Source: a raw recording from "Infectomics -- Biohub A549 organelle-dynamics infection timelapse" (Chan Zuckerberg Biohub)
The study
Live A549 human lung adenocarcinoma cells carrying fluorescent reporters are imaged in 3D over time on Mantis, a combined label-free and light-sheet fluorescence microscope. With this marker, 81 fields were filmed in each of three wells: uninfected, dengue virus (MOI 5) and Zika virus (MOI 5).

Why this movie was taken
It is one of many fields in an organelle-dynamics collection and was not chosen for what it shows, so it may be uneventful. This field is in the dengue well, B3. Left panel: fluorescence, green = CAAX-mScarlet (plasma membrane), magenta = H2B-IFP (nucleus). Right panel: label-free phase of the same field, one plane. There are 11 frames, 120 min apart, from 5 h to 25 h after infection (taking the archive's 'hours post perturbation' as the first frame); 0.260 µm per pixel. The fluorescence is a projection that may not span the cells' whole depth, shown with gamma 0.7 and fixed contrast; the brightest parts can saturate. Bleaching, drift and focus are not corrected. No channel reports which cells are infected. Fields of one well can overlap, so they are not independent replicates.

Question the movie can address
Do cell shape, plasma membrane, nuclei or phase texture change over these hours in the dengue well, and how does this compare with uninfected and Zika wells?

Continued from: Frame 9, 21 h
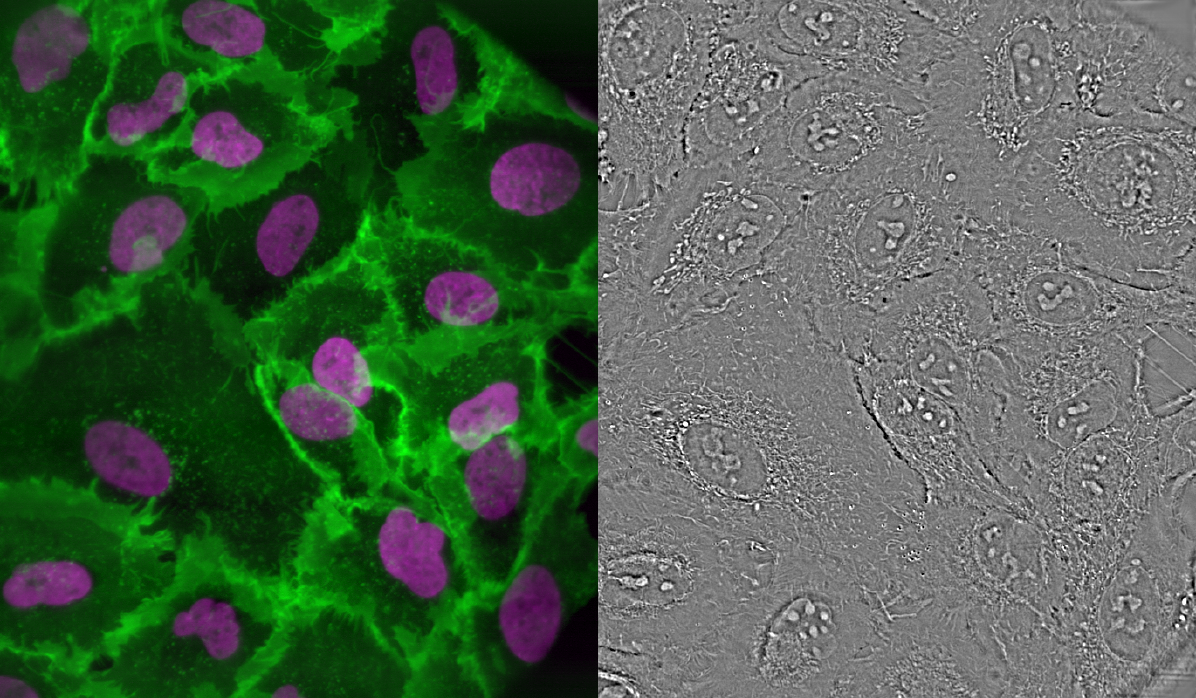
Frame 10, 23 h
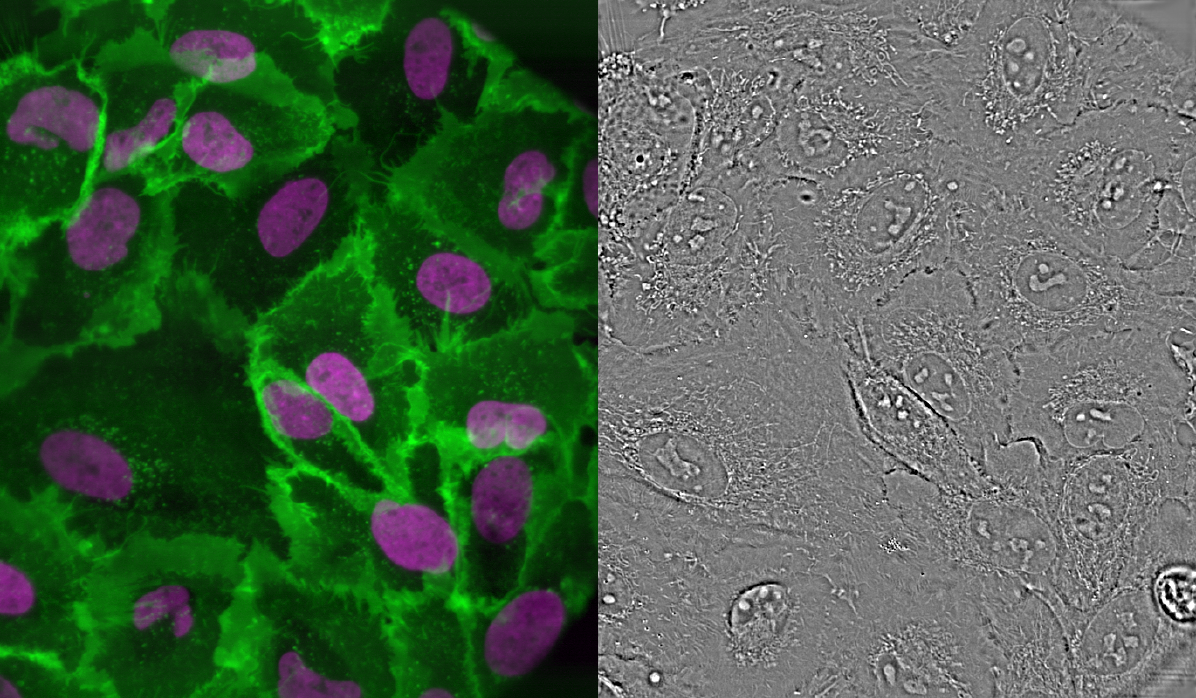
The lower paired cell has contracted into a narrow spindle. Its CAAX-rich margins converge around the nucleus, phase shows dense edges, and the two overlapping nuclei now lie side by side with membrane between them. Actomyosin contraction during migration could do this, as could early detachment; its nucleus is still whole. The low-CAAX space beside them has largely filled as neighbouring membrane spreads. The right-edge gap has also mostly closed, so that opening was temporary.

At upper left, a cell with an indented nucleus abuts a bright, thick CAAX border, and its crowded cytoplasm holds refractile granules and small vesicles. It probably slid down from the top corner, where a similarly dim, broad nucleus lay at 21 h; stress or infection is possible but unproven.

A third division is likely at upper right. A large oval nucleus of about 360 µm² with ragged nucleoli has been replaced by one of about 220 µm² with roughly 40% less total H2B, and a second nucleus beside it is cut by the field edge. Plate and furrow were missed. The kidney-shaped daughter's nucleus is bent into a hook around its granular organelle cluster, while the lobed nucleus below the pair has smoothed.

A round, highly refractile body at the lower right edge could be a rounded or detached cell; fluorescence there is too weak to tell mitosis from death.

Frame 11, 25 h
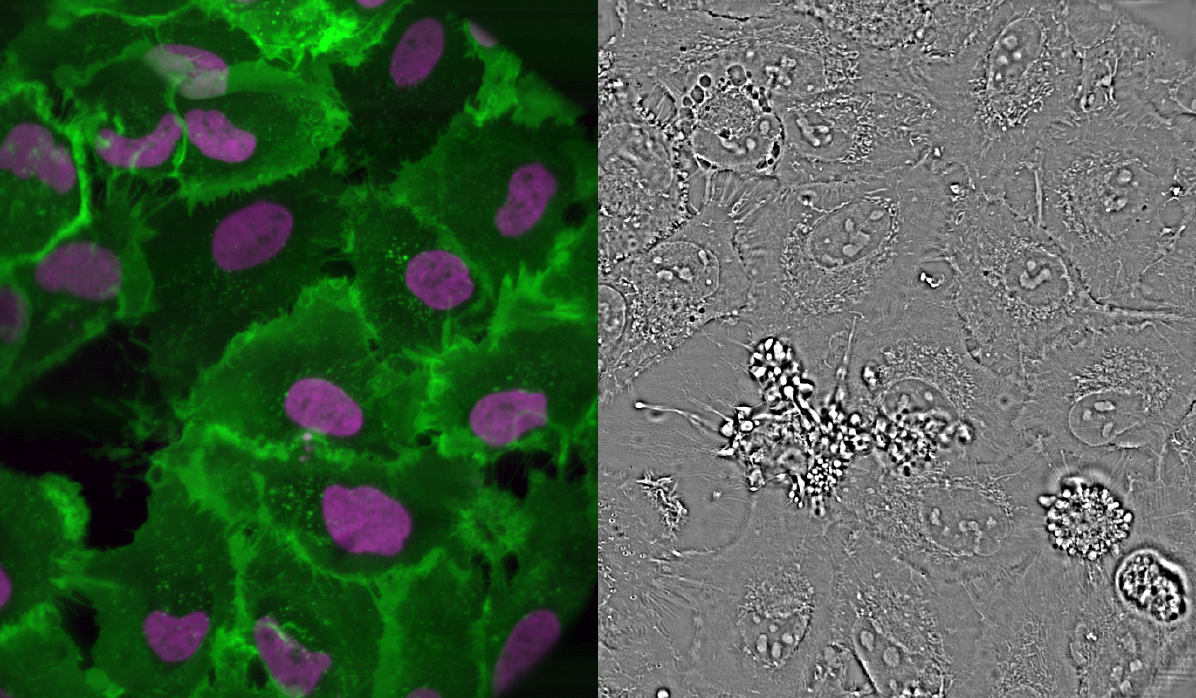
Cell death has now struck the sheet, the first clear loss in this movie. Three nuclei present at 23 h are gone: those of the spindle-shaped paired cell, the very broad cell and the cell below the lobed nucleus. A cluster of refractile blebs and beads with trailing fibres lies between the first two sites, and small H2B fragments sit beside the surviving paired nucleus. This suggests apoptosis, in which caspases cut up chromatin and actomyosin drives blebbing, though the broad cell could simply have detached.

A blebbed sphere now lies where the third nucleus was, and the round body nearby looks granular, favouring death over mitosis. Their weak fluorescence probably means they have risen above the projected depth. Survivors are spreading into vacated space, but a bare gap crossed by residual fibres remains on the left.

At upper left, new vacuoles up to about 4 µm across ring the cell with the bent nucleus, one of the daughters of the division inferred at 17 h; its nucleus is now a crescent around the same granular cluster. Its sister shows none, so vacuolation is a cell-by-cell response. At this age three uninfected fields show neither vacuole rings nor blebbed remains. That fits a viral effect, but with one well each and no infection marker it does not prove one.

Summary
A549 cells form a flat, motile sheet in which lamellae, probably actin-driven, advance and withdraw, and tethered edges leave retraction fibres. From 5 to 13 h, cells closed gaps, exchanged neighbours and shifted their granular organelles, while nuclei bent and recovered, probably as crowding changed. The sheet was still cycling: one cell was at metaphase at 15 h and had apparently divided by 17 h, a second division was inferred at 17 h from a matched pair of small nuclei that doubled in area by 19 h, and a third is likely at upper right by 23 h, where a nucleus lost about 40% of its area and H2B. Between 15 and 17 h the very broad cell's compact nucleolus became ragged and stayed so. Gaps opened and closed again from 19 to 23 h. One cell contracted to a spindle at 23 h, and a round refractile body appeared. By 25 h three nuclei were lost: blebbed remains and small H2B fragments lay near the former sites of the spindle and the very broad cell, and a blebbed sphere replaced a third cell. This suggests apoptosis of some cells, while most neighbours remained spread around a bare gap. Dengue could have been replicating throughout, but nothing here reports it.

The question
Shape, membrane margins and nuclear outlines changed throughout, but until 21 h most changes fit migration, crowding and division. The clearest change is late and in phase texture: strongly refractile material covered about 1% of the field or less until 23 h and about 7% at 25 h. At 25 h the same measure gave about 6% in a second dengue field, 8% in the Zika field and at most 0.3% in three uninfected fields, which kept dividing without blebbed remains or vacuole rings. The Zika field also left beaded remains with H2B fragments. The second dengue field had a ring of vacuoles at 25 h, but refractile bodies were already present there and in the Zika field at 5 h. Markedly indented nuclei were commonest late in the Zika field (about a third), against 7 to 16% in uninfected fields, 12% here and 28% in the second dengue field. Late death and vacuolation therefore go with the infected wells, which makes imaging stress alone less likely. One well per condition, few fields, differing cell density and no infection marker prevent a firm attribution or a dengue-specific signature. In other cells, dengue protease activity was detectable from about 8 h (PMC9640912), so the timing is compatible.

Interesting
1. Death appears within one or two frames and leaves adjacent cells spread. It could reflect late, cell-autonomous virus-induced apoptosis, or local stress. I am fairly sure of death, less sure of cause. Caspase-3 reporting with dengue NS3 or envelope staining, 10-min imaging and unilluminated controls would test it.

2. At 25 h, vacuoles up to about 4 µm ring one cell at upper left, a daughter of the division inferred at 17 h, while its sister has none. Its bent nucleus had hugged a compact granular cluster since 19 h. The vacuoles could be swollen endosomes, macropinosomes or dilated ER; in other work, Zika causes ER-derived vacuolation and paraptosis-like death (PMC6971992). They are clear, their identity is a guess. LAMP1, dextran and ER markers plus viral staining would separate these.

3. The very broad cell kept one compact nucleolus to 15 h, then a ragged, fainter one from 17 to 23 h, before its nucleus was lost at 25 h. The nucleus is traceable in every frame, so the change is real; whether it led to death is unknown. Nucleolar stress, as reported for Zika in neural cells (PMC5709411), or ordinary remodelling could explain it. Faster imaging with a fibrillarin or nucleophosmin reporter, compared across wells, would test it.

